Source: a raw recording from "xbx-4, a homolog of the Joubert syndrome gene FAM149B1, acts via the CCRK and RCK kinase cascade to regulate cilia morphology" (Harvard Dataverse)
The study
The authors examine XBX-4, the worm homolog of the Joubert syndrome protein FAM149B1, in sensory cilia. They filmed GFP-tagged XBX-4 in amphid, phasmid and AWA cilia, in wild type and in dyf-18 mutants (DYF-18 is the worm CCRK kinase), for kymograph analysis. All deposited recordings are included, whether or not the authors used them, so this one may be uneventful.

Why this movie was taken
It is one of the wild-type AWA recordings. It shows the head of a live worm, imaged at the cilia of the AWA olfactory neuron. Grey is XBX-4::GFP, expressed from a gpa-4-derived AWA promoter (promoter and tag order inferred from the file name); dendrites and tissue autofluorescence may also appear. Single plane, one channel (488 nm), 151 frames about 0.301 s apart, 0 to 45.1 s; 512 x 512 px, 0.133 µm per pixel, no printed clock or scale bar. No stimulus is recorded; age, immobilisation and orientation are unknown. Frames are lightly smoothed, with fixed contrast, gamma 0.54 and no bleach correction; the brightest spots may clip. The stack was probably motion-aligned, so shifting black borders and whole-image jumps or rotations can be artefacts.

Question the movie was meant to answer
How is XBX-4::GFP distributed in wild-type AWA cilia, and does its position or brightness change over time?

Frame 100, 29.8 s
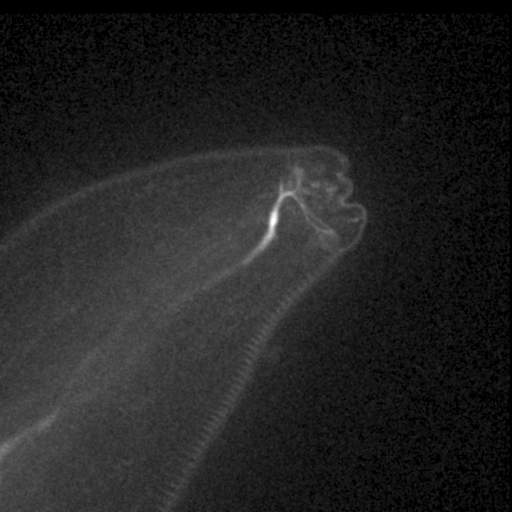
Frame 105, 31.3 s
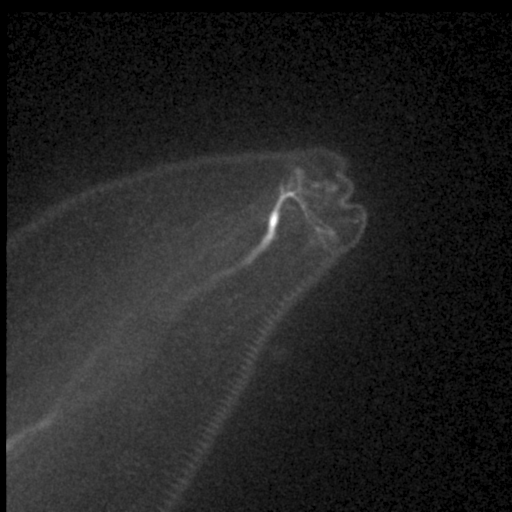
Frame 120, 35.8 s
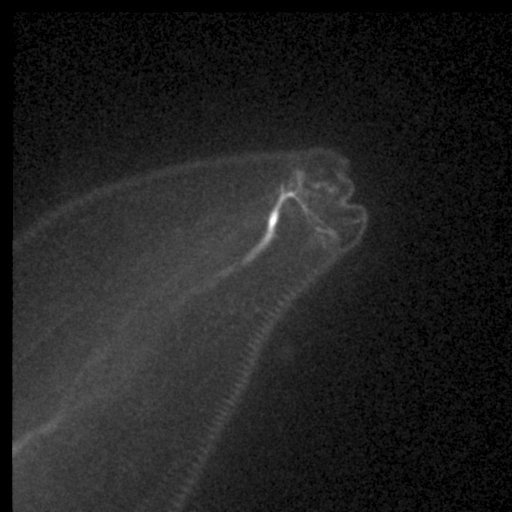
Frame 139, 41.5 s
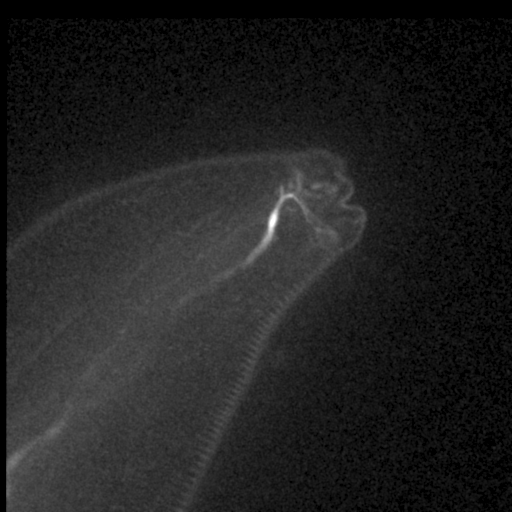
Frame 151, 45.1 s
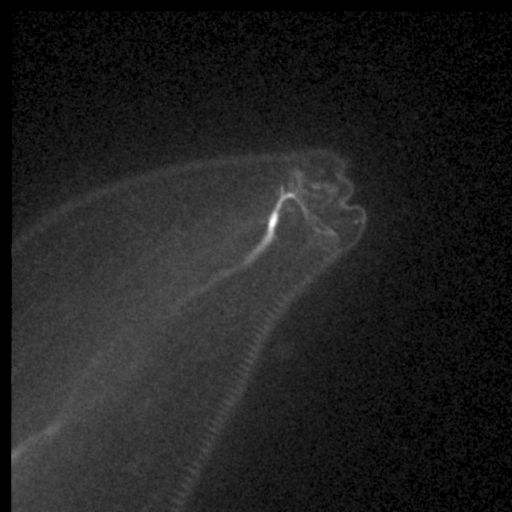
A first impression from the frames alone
XBX-4 moves outward in the wild-type AWA stalk at near-IFT speed. This movie: a brightening about 10% above the local average advances nearly 2 µm outward at 0.6-0.7 µm/s (37.3-40.1 s). Weaker tracks follow the same route at 22.6-25 s (about 0.75-0.8 µm/s) and 41.5-45 s (about 0.5 µm/s). Established: anterograde IFT in middle segments of worm cilia runs at about 0.75-0.79 µm/s. Inference: a small part of XBX-4 rides IFT trains, or a cargo on them, on top of a large persistent base pool. The signal is close to noise and cannot be judged from single stills, so it is a candidate and not proof.

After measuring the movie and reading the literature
Faint outward pulses of XBX-4 in AWA stalk
In one of two testable normal worms, a Joubert-syndrome-related protein seems to move outward in faint pulses along an odour-sensing cilium at about half a micrometre per second, as cargo on the cilium's transport trains might; this is what the recordings were made to measure.

The AWA cilium in this wild-type worm has a bright basal swelling, a stalk of about 5 um and a bend where fine processes begin. The claim was that a faint brightening travels outward along the stalk near IFT speed.

What speaks against it comes first. The directional signal appears only when each frame's mean stalk brightness is subtracted; without that, pooled lines are not significant over all frames. It weakens at a 20-frame baseline, is absent in frames 1-68, and 0 of 2 other testable wild-type movies show it, although synthetic 10% trains were recovered in both. In 086 the traced line may be mainly dendrite; two other paths there were negative too. The background beside the stalk also gives a weak outward line. The subtraction could in principle reshape a focus drift into apparent movement.

What speaks for it: with the subtraction, a free line search ranks first an outward track from frame 124 at 0.65 um/s and +10%, p=0.012, which is the first reader's event, speed and size. Its p ranges from 0.008 to 0.19 with baseline width, and without the subtraction a line from frame 74 ranks first instead. One of three claimed tracks therefore passes, fragilely. Pooled over all frames, outward power is about twice inward, peaking near 0.5 um/s, p 0.0075 or less at the baseline used from the start; it persists without frames 120-151 (p 0.005). It survives three alignments, flips on time reversal, and is not significant off the stalk.

The test finds a case anyone can see. In 2 of 2 dyf-18 worms the same reporter streams outward in many tracks. Without the subtraction those tracks too are missed in 3 of 4 segments, while with it 085 and 086 stay negative, so the step neither invents direction there nor is optional. Smoothing, gamma and clipping are unlikely causes: clipped pixels lie toward the swelling and dendrite, and smoothing has no direction. The unsmoothed stack was not available.

So outward XBX-4 movement is likely in this one worm. Its carriage by IFT trains is untested; no IFT marker was filmed. I claim nothing about wild-type worms in general.

The nearest paper opened shows OSM-6 moving almost only in the AWA stalk. The deposit was made for kymographs and velocities of XBX-4::GFP in AWA, and the paper could not be opened. Nothing is left as new, and it scores low.

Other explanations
1. Focus or tilt drift sweeping along a bent stalk, reshaped by the mean subtraction: about 12%. For: dependence on that step, brightness drift at frames 17-40, no outward excess in frames 1-68, weak outward line in the adjacent background. Against: such sweeps should go both ways; dyf-18 shows the step recovers real tracks and 085/086 show it does not create them.
2. Noise selection: about 6%. Single line p 0.008-0.19 by baseline; pooled p up to 0.0075 at the pre-set baseline, 0.115 at the widest.
3. Residual motion or registration error: about 4%. Three registrations agree; rotation steps in frames 125-134 are 0.25 degrees or less.
4. Real outward movement not on IFT trains (vesicle, membrane bulge): about 3%. No membrane or soluble GFP control among the files.

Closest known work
Nearest paper opened: PMC11593760. Endogenous OSM-6::split-GFP movement in AWA is seen in the primary stalk and very rarely in thin branches; same cell and region, different protein. What differs is only that XBX-4 moves there, which the source deposit set out to measure, so nothing is left as new.
PMC11043347 (opened in passages): phasmid IFT components start from a base pool, cross the transition zone slowly, then accelerate as OSM-3 replaces kinesin-II; other cells and proteins.
PMC9391949 (passages): XBX-4 regulates DYF-18; no XBX-4 motility in those passages.
PMC13126320 (opened): xbx-4 mutant behaviour; no motility in the part read.
PMC8692433 (source): not openable; same protein, cell, genotypes and measurement by the record.
PMC2063699: not openable, so the 0.75-0.79 um/s figure was not checked.

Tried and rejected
Registration error as sole cause. Analysis without common-mode subtraction: not significant in pooled wild-type data except one of three baselines for frames 76-151 (p 0.010), and insensitive to plain dyf-18 tracks in 3 of 4 segments. Fine process and dendrite: no directional signal. One-sided outward power against block surrogates: dropped as evidence because it is also high in non-directional lines and in 085/086. Movie 074: undefined ratio. Lag cross-correlation for local speed: unstable.

